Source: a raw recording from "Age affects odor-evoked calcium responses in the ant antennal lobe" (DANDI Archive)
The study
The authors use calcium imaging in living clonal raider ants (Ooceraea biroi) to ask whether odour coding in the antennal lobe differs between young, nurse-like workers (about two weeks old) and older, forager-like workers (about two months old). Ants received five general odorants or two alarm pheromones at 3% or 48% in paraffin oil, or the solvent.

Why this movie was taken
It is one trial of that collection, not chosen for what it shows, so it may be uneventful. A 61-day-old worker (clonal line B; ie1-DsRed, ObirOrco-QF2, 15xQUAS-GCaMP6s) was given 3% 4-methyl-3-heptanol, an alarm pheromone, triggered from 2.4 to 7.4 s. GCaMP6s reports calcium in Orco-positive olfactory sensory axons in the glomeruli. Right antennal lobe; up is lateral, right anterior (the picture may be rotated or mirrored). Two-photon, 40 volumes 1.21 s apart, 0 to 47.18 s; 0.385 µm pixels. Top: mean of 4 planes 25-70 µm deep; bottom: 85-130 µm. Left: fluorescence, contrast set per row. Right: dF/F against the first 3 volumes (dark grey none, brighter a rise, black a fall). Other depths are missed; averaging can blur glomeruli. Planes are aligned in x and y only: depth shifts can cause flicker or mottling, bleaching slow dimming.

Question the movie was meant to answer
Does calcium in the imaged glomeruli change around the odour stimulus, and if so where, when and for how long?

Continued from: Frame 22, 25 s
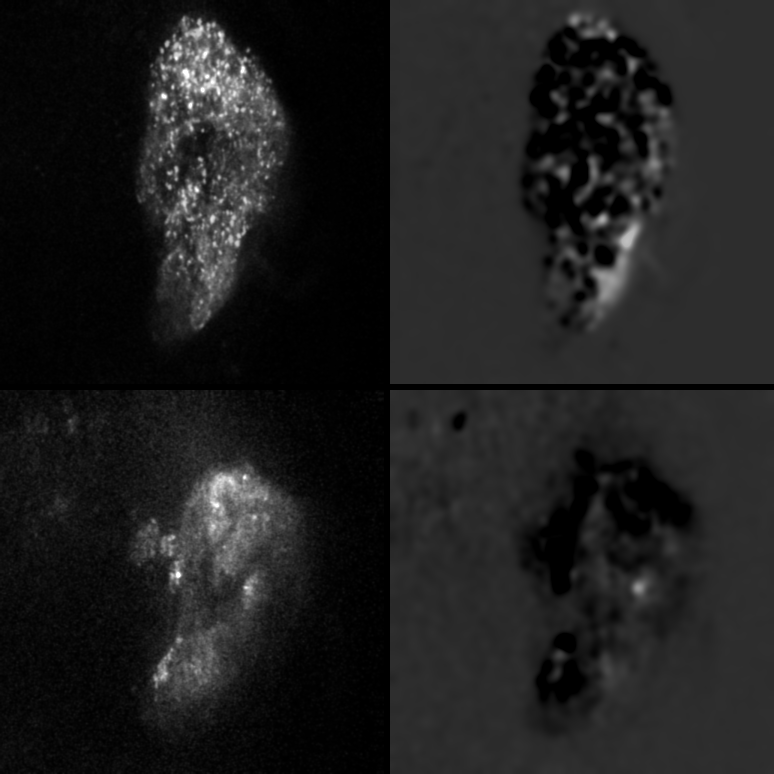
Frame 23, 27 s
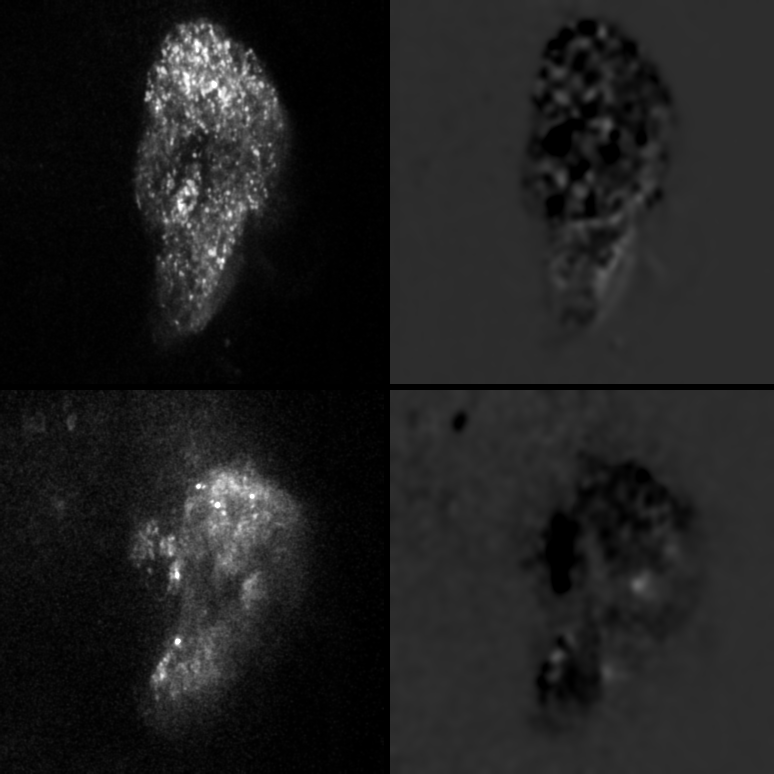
The brain is returning from its third lurch, about 19 s after the odour trigger ended, and the superficial axons again recover as the narrow-end band collapses. Within one volume, granular terminals refilled much of the lobe, the axon-poor core narrowed, and the extra rim at the broad tip disappeared. The small object beyond the superficial narrow end is faintly back, which points to realignment rather than calcium recovery. A thin new rise crosses the lobe where it narrows; its line-like shape suggests a slightly displaced layer of terminals rather than one activated glomerulus.

Deep axons recover unevenly: the upper lobe and narrow end regain signal, but the side cluster stays low and the ring-shaped object is dim. The deep narrow-end patch has not yet grown as the superficial band weakens and stays about 20% above baseline, so the two do not trade signal here. The patch opposite the side cluster persists, weaker and more diffuse. Its terminals are probably losing calcium slowly, but this soon after a lurch part of the change could be positional.

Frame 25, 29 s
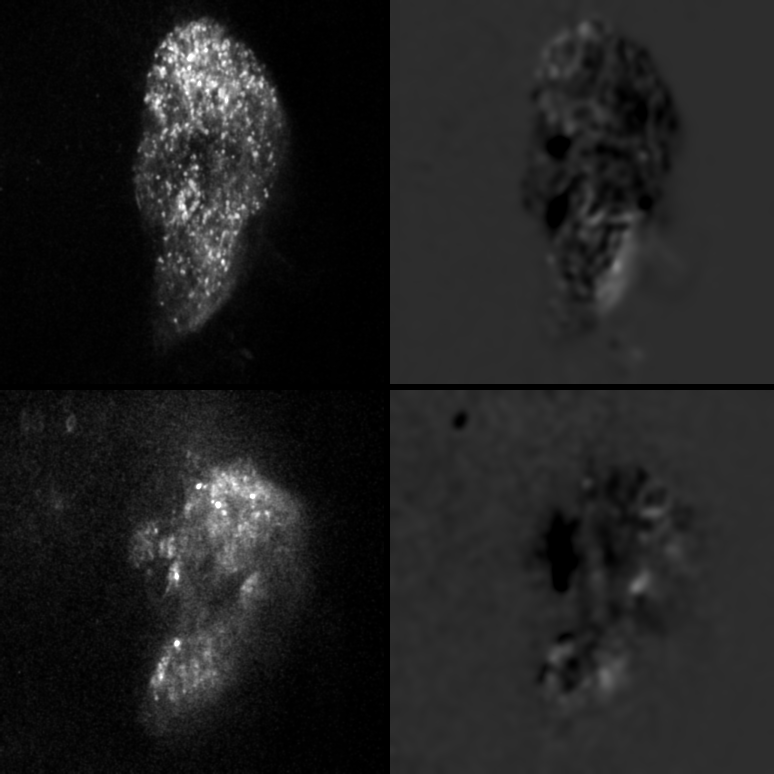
The brain continues back toward its resting depth about 22 s after the odour trigger ended, but settles with a residual offset. Superficial terminals have refilled the coarse mosaic of falls, leaving round and slit-like deficits as at 10 s. Deep upper-lobe and narrow-end axons also recover, while the side cluster stays low and the ring-shaped object outside the deep lobe remains dimmed.

The collapse of the superficial narrow-end band was short-lived: it thickened and brightened at 28 s and remains strong. A small object beyond the narrow end now shows a rise beside a fall, so displaced tissue probably contributes to the band. The deep patch at nearly the same lateral position grew with realignment, to almost 50% above baseline. It has now dropped in two lurches and regrown after each, which suggests a glomerulus with lasting raised calcium moving in and out of the planes.

The patch opposite the side cluster rebounded to about 40% at 28 s, then fell and narrowed into an oblique streak. Its terminals are probably still being cut differently, on top of a calcium signal that is slowly waning.

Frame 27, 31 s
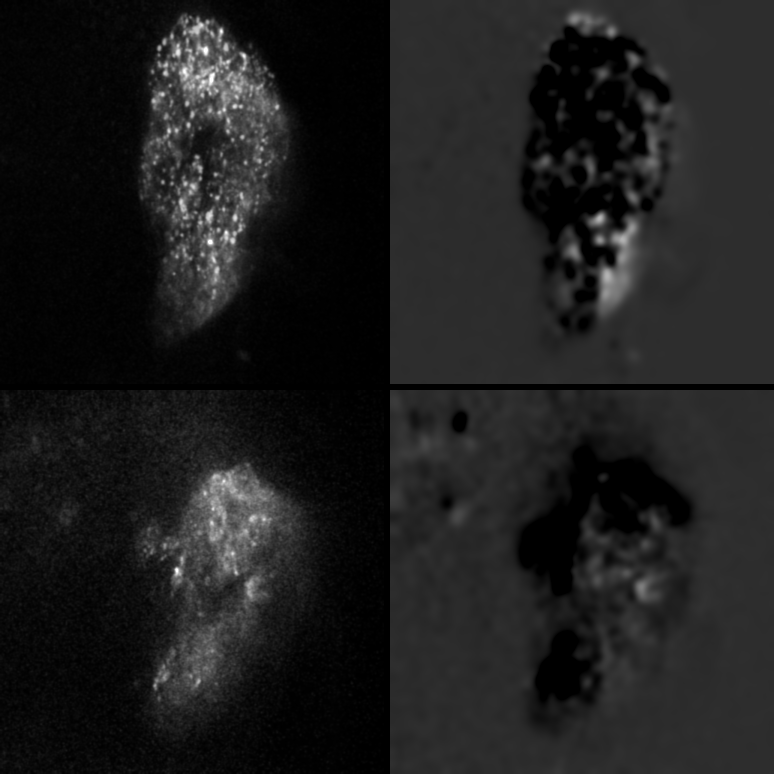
The brain lurched a fourth time, about 24 s after the odour trigger ended and 7 s after the third lurch began. This recurrence so late fits intermittent body or gut movement better than olfactory activity, although lasting arousal cannot be excluded. At 30 s the lobe was still near its residual offset. One volume later, superficial terminals broke into the same coarse mosaic of falls as at 24 s and the axon-poor core widened. Deep upper-lobe, side-cluster and narrow-end axons dropped, and the ring-shaped object outside the deep lobe vanished as other faint objects appeared nearby.

The superficial narrow-end band brightened again and a rim appeared beyond the broad tip, as expected if tissue slid into the planes. The deep narrow-end spot had already faded at 30 s, before this lurch, so smaller movements may also alter it.

The deep patch opposite the side cluster changed from compact to a crescent while neighbouring deep terminals rose. Its terminals are probably being cut differently. It remains about 25% above baseline while upper-lobe axons fall, which still suggests some raised calcium, now weaker than at 15 s.

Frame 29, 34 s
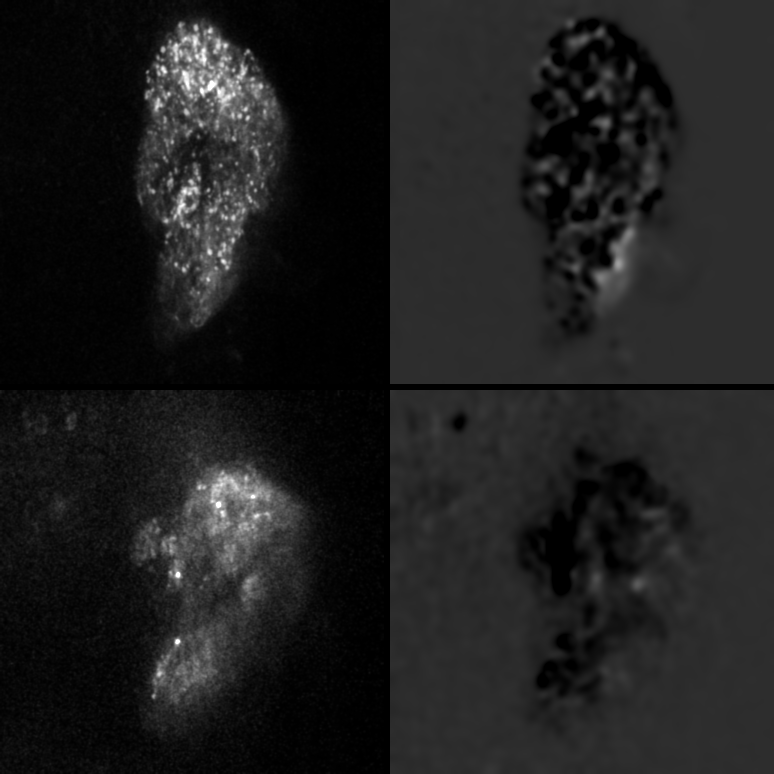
The brain held most of its fourth displacement for one volume, then slid back toward rest by about 26 s after the odour trigger ended. At 33 s the deep clusters had refilled only slightly, while superficial terminals showed added signal along the same side as the narrow-end band. One volume later, deep upper-lobe, side-cluster and narrow-end axons recovered sharply, the superficial falls broke into a finer mosaic, and the rim beyond the broad tip disappeared. The ring-shaped object outside the deep lobe is faintly visible again, which supports realignment rather than axons regaining calcium.

The narrow-end band shortened and weakened but remains, and the axon-poor core is still open, so the return is incomplete.

The deep patch opposite the side cluster shrank from a crescent to a small spot as neighbouring deep rises faded. Much of that drop is shared with its surroundings and so is probably displacement: compared with nearby axons the patch is still about 25 to 30% brighter, as during the lurch. Its terminals form a compact, glomerulus-like oval whose remaining rise fits a slowly decaying response.

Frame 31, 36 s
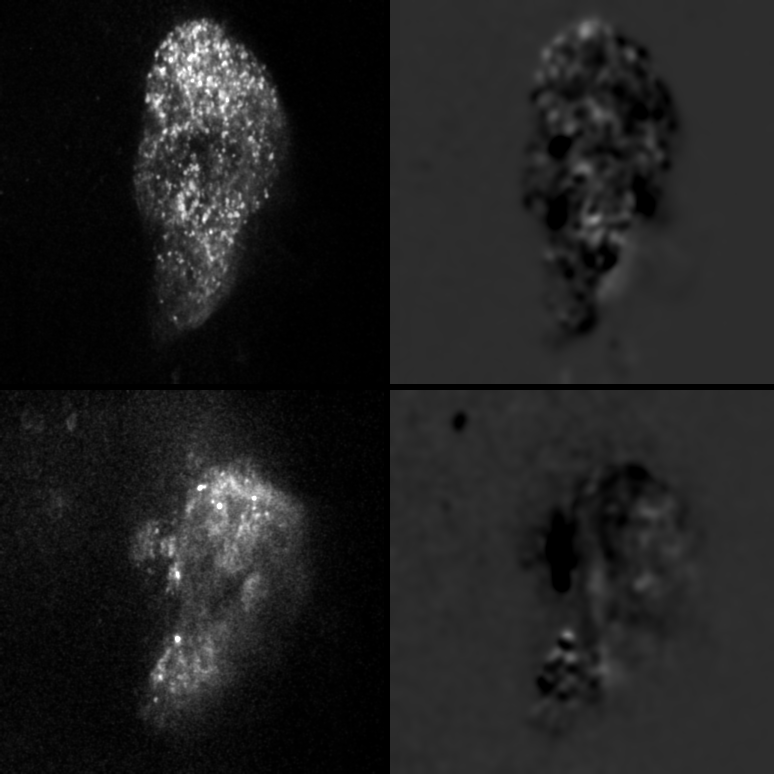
The brain has come back from its fourth displacement, about 29 s after the odour trigger ended, but has probably settled slightly off its resting position. By 35 s the superficial terminals had refilled most of their falls and the axon-poor core had largely closed, leaving the familiar round and slit-like deficits. One volume later, small rises appeared between the falls, at the broad tip and where the lobe narrows, while a new deficit opened on the narrow-end band's side. Neighbouring gains and losses fit terminals shifted a little within the planes better than odour-driven calcium, which should fill whole glomeruli.

The narrow-end band faded further to a faint smear. Deep upper-lobe axons also recovered, and the narrow end became a fine mosaic of rises beside falls; the side cluster remains low.

The patch opposite the side cluster is still a compact oval of terminals, but its rise is down to about 10% and merges into weak rises along that flank. Its height above nearby axons has fallen by more than half since 15 s, even near rest, as expected if a prolonged pheromone response is fading; the slight offset makes the exact level uncertain.

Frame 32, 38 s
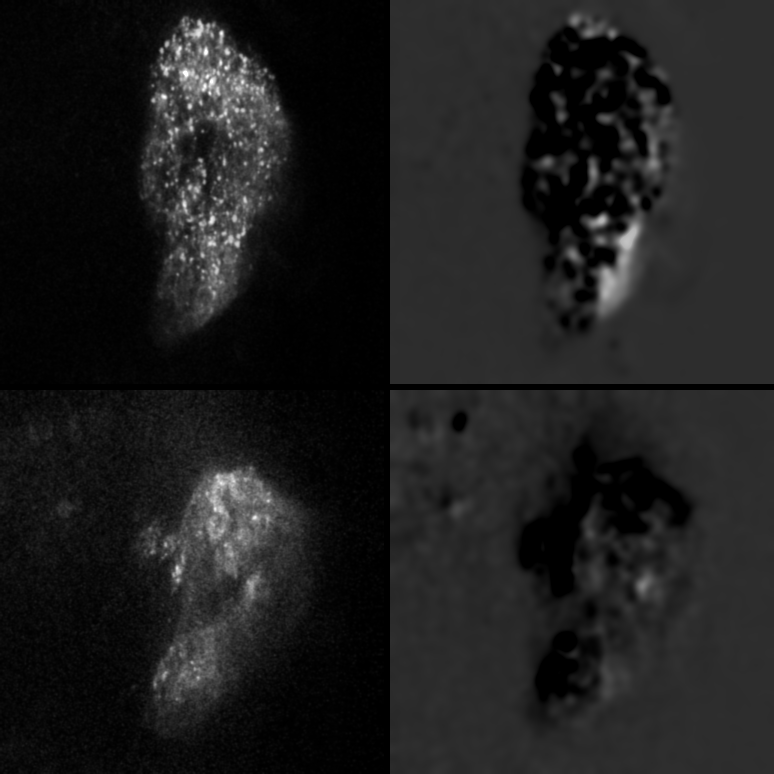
The brain lurched a fifth time, about 30 s after the odour trigger ended and roughly 6 s after the fourth lurch. The last lurches have come every 6 to 7 s, so a recurring motor act such as gut or muscle contraction is more likely than olfactory activity, although its source is not visible. Within one volume, superficial terminals broke into the coarse mosaic of 24 and 31 s and the axon-poor core widened. Deep upper-lobe, side-cluster and narrow-end axons dropped together, and bright points among them vanished. The ring-shaped object outside the deep lobe was lost too, so tissue has left the planes.

The superficial narrow-end band went from a faint smear to a strong, smooth strip, with a rim beyond the broad tip, again fitting tissue sliding in.

The patch opposite the side cluster sharpened into a brighter oblique streak, standing apart from the flank it had merged with at 36 s. Its terminals are probably being cut differently: this sudden gain coincides with movement, unlike the slow rise of 8 to 15 s, so it is not evidence of renewed calcium entry.

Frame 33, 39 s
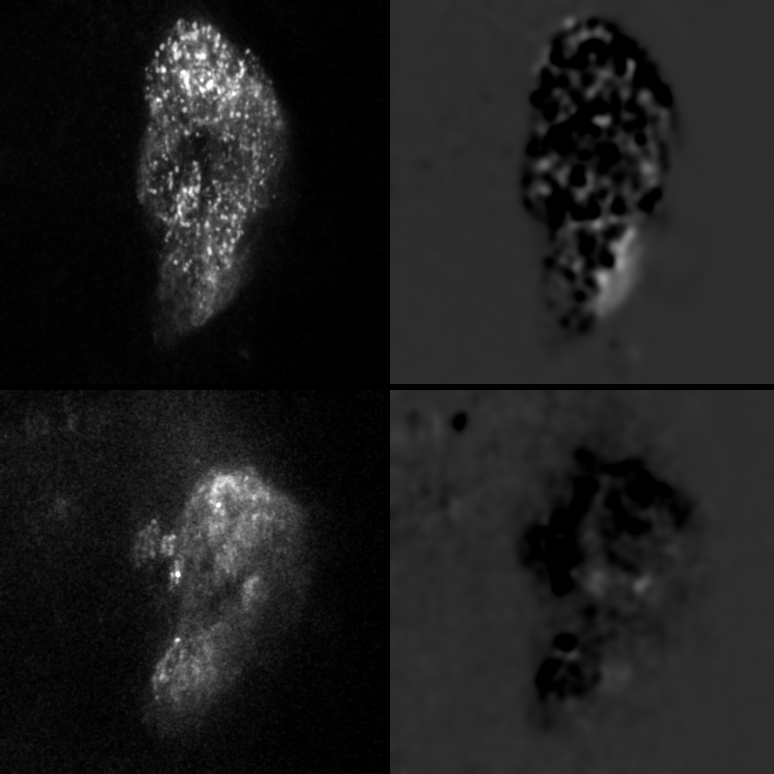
The brain has begun to slide back from its fifth lurch, about 31 s after the odour trigger ended, with superficial tissue realigning ahead of the deep lobe. Within one volume, superficial terminals split the merged falls into a finer mosaic, and most of the rim beyond the broad tip disappeared. The small object beyond the narrow end came faintly back into view, slightly off its resting place, which axon calcium could not cause. The axon-poor core is still open, so the return is only partial.

The narrow-end band weakened but kept its smooth outline, as expected of displaced tissue starting to leave the planes.

Deep side-cluster and narrow-end axons regained a few bright points but remain well below baseline, and the ring-shaped object is barely visible. The patch opposite the side cluster shrank from a bright streak to a weaker spot, while a faint rise lies toward the side cluster. Its terminals again changed with brain position, so their brief 38 s gain was probably displacement, on top of the weak remainder of an earlier calcium rise.

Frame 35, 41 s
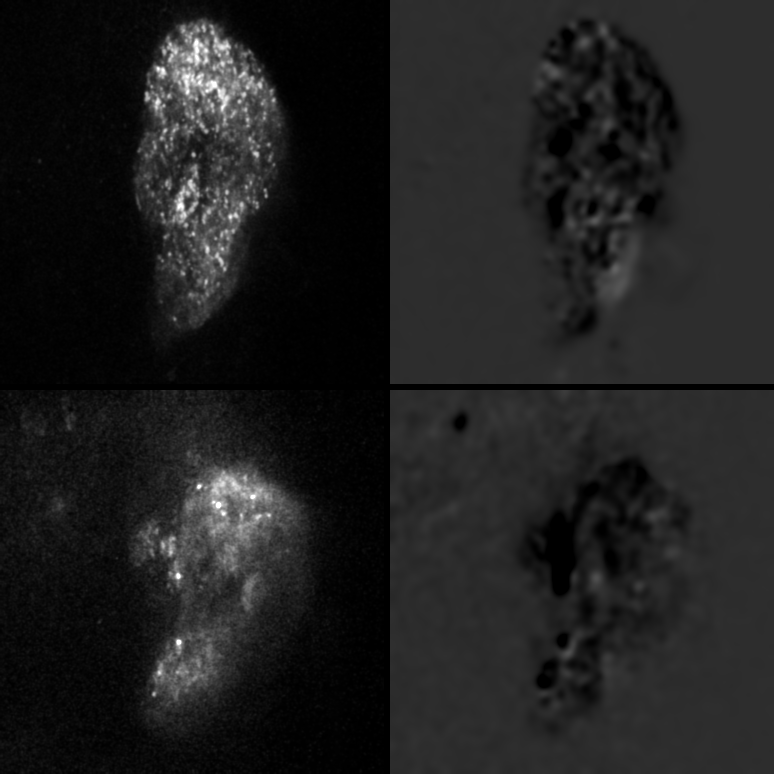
The brain has slid most of the way back from its fifth lurch, about 34 s after the odour trigger ended. Most superficial recovery came by 40 s, when the merged falls broke up; by 41 s terminals had refilled much of the lobe and the axon-poor core had narrowed, leaving round and slit-like deficits again. Deep upper-lobe and narrow-end axons regained bright points and signal more gradually. The strip of the side cluster facing the lobe stays low and the ring-shaped object is dimmed, so deep tissue remains offset.

The superficial narrow-end band thinned to a line at 40 s, then became a faint, smooth smear, as expected of tissue still settling in the planes.

The terminals of the patch opposite the side cluster still form a glomerulus-like oval, but their rise is almost gone. The drop since 38 s partly undoes a gain made by the lurch. The longer decline, from about 60% at 15 s to 40% at 24 s and 10% at 36 s, is what a decaying pheromone response would give. The deep narrow-end patch, about 10% above baseline, has declined too.

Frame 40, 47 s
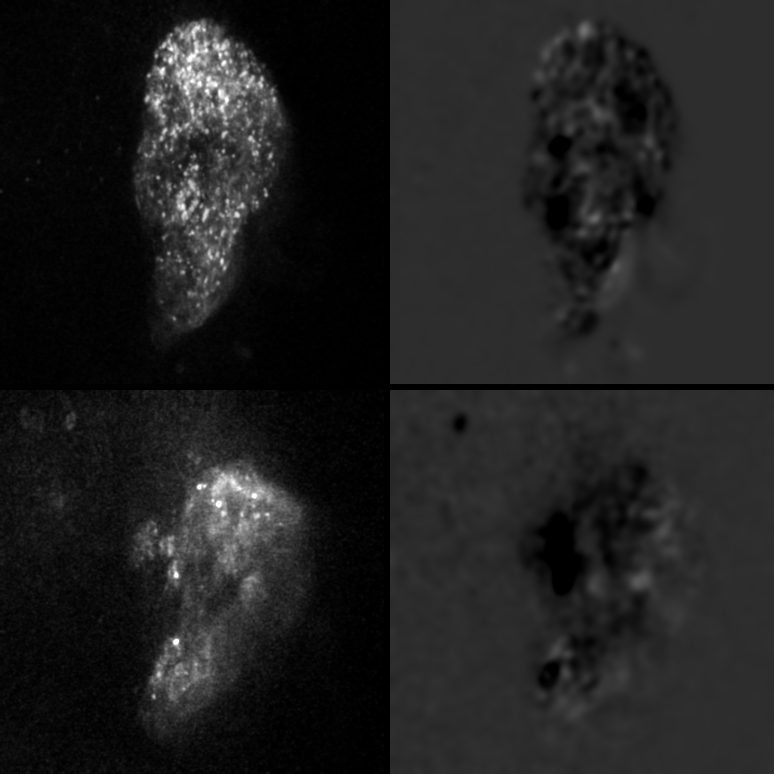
The brain stayed closer to rest over this last stretch, with no sixth large lurch by about 40 s after the odour trigger ended, so the 6 to 7 s rhythm did not hold. Superficial terminals came nearest to baseline at 44 to 45 s, when the narrow-end band vanished. A smaller shift by 46 s faintly restored the band and darkened axons near the deep narrow end.

The deep patch opposite the side cluster, within a few percent of baseline at 44 to 45 s, brightened again to nearly 20% with that shift, so this small return is probably displacement. The side cluster, which dimmed step by step through the recording, stays about 40% low; slow drift or bleaching probably adds to a local offset. The ring-shaped object outside the deep lobe is dim but visible.

Overall, two deep glomeruli probably responded to the pheromone: calcium rose from about 7 to 8 s, peaked near 15 s and faded over the next 20 to 30 s. The delay and the movement leave some doubt, but rises with a slow onset recurred with this odour in another trial of this ant and in other ants, and did not appear with ethylpyrazine. A brief response, or one at unsampled depths, could still have been missed.

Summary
In the antennal lobe, sensory axons sharing a receptor generally converge on one glomerulus, so calcium rises in their terminals would show which receptor types the pheromone engaged. At 0 s the GCaMP6s-labelled axons were at rest. The odour was triggered from 2.4 to 7.4 s. At 4 s one edge of the superficial narrow end brightened, but this edge had flickered before the odour. From 6 s the brain probably shifted in depth: deep, then superficial axons darkened and a ring-shaped object outside the lobe vanished, with partial return by 8 to 12 s. Similar lurches began at 17, 24, 31 and 38 s, each followed by recovery; none had an odour trigger. The edge signal repeatedly returned with them, so displaced tissue probably explains it. Two compact deep patches, one opposite the side cluster and one in the narrow end, emerged at 7 to 8 s and peaked at about 60% above baseline near 15 s, while the brain was nearly still. Both then faded over 20 to 30 s, interrupted by the lurches. The side cluster dimmed step by step to about 40% below baseline.

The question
Probably yes, in two deep glomeruli, slowly and late. Their calcium signal rose around the end of the odour, peaked about 12 s after its start and outlasted it by 20 s or more. The narrow-end patch vanished in the 17 s lurch, dropped at 24 s and returned between lurches; the other held near 40 to 50% through both. Displacement explains neither course well. In a second trial of this ant with the same odour both sites showed slow rises. Two other ants also brightened opposite the side cluster, and one of them clearly in the narrow end. This ant showed neither with ethylpyrazine. No solvent trial was compared, and the exact sizes are uncertain because the planes cut the glomeruli differently as the brain moved. The broad falls at 6 to 7 s and later (24 and 34 s among them) are displacement. The 4 s edge streak is not a convincing response, and a brief or unsampled one cannot be excluded.

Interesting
1. The deep responses are slow: they began about 5 s after the trigger and lasted tens of seconds, longer than GCaMP6s decay alone should allow. Odour lingering near the antenna or persistent receptor firing could cause this. Measuring the odour pulse at the antenna, with shorter pulses and 48% trials, would separate them.

2. The patch opposite the side cluster, an oval sometimes resolving into a crescent of terminals, is probably one glomerulus cut at varying depths. I am fairly confident that its calcium rose, less so about how far. Solvent trials, denser depth sampling and a calcium-insensitive axon label would settle that.

3. The brain lurched five times, at intervals of about 11, 7, 7 and 6 s, then no large lurch followed by 47 s. A recurring motor act, such as gut or muscle contraction, is likely. Pheromone-induced arousal is weakly supported: the second trial with this odour showed gradual drift rather than such sharp lurches, while the ethylpyrazine trial showed one near 23 s. Filming the body would test both.

4. The side cluster kept dimming while superficial terminals nearly realigned. Slow local drift is likeliest, suggesting that the lobe deforms rather than moving rigidly, with bleaching a possible contributor. A prolonged, pheromone-specific calcium fall is unlikely, because the same strip also dimmed with ethylpyrazine, though less.

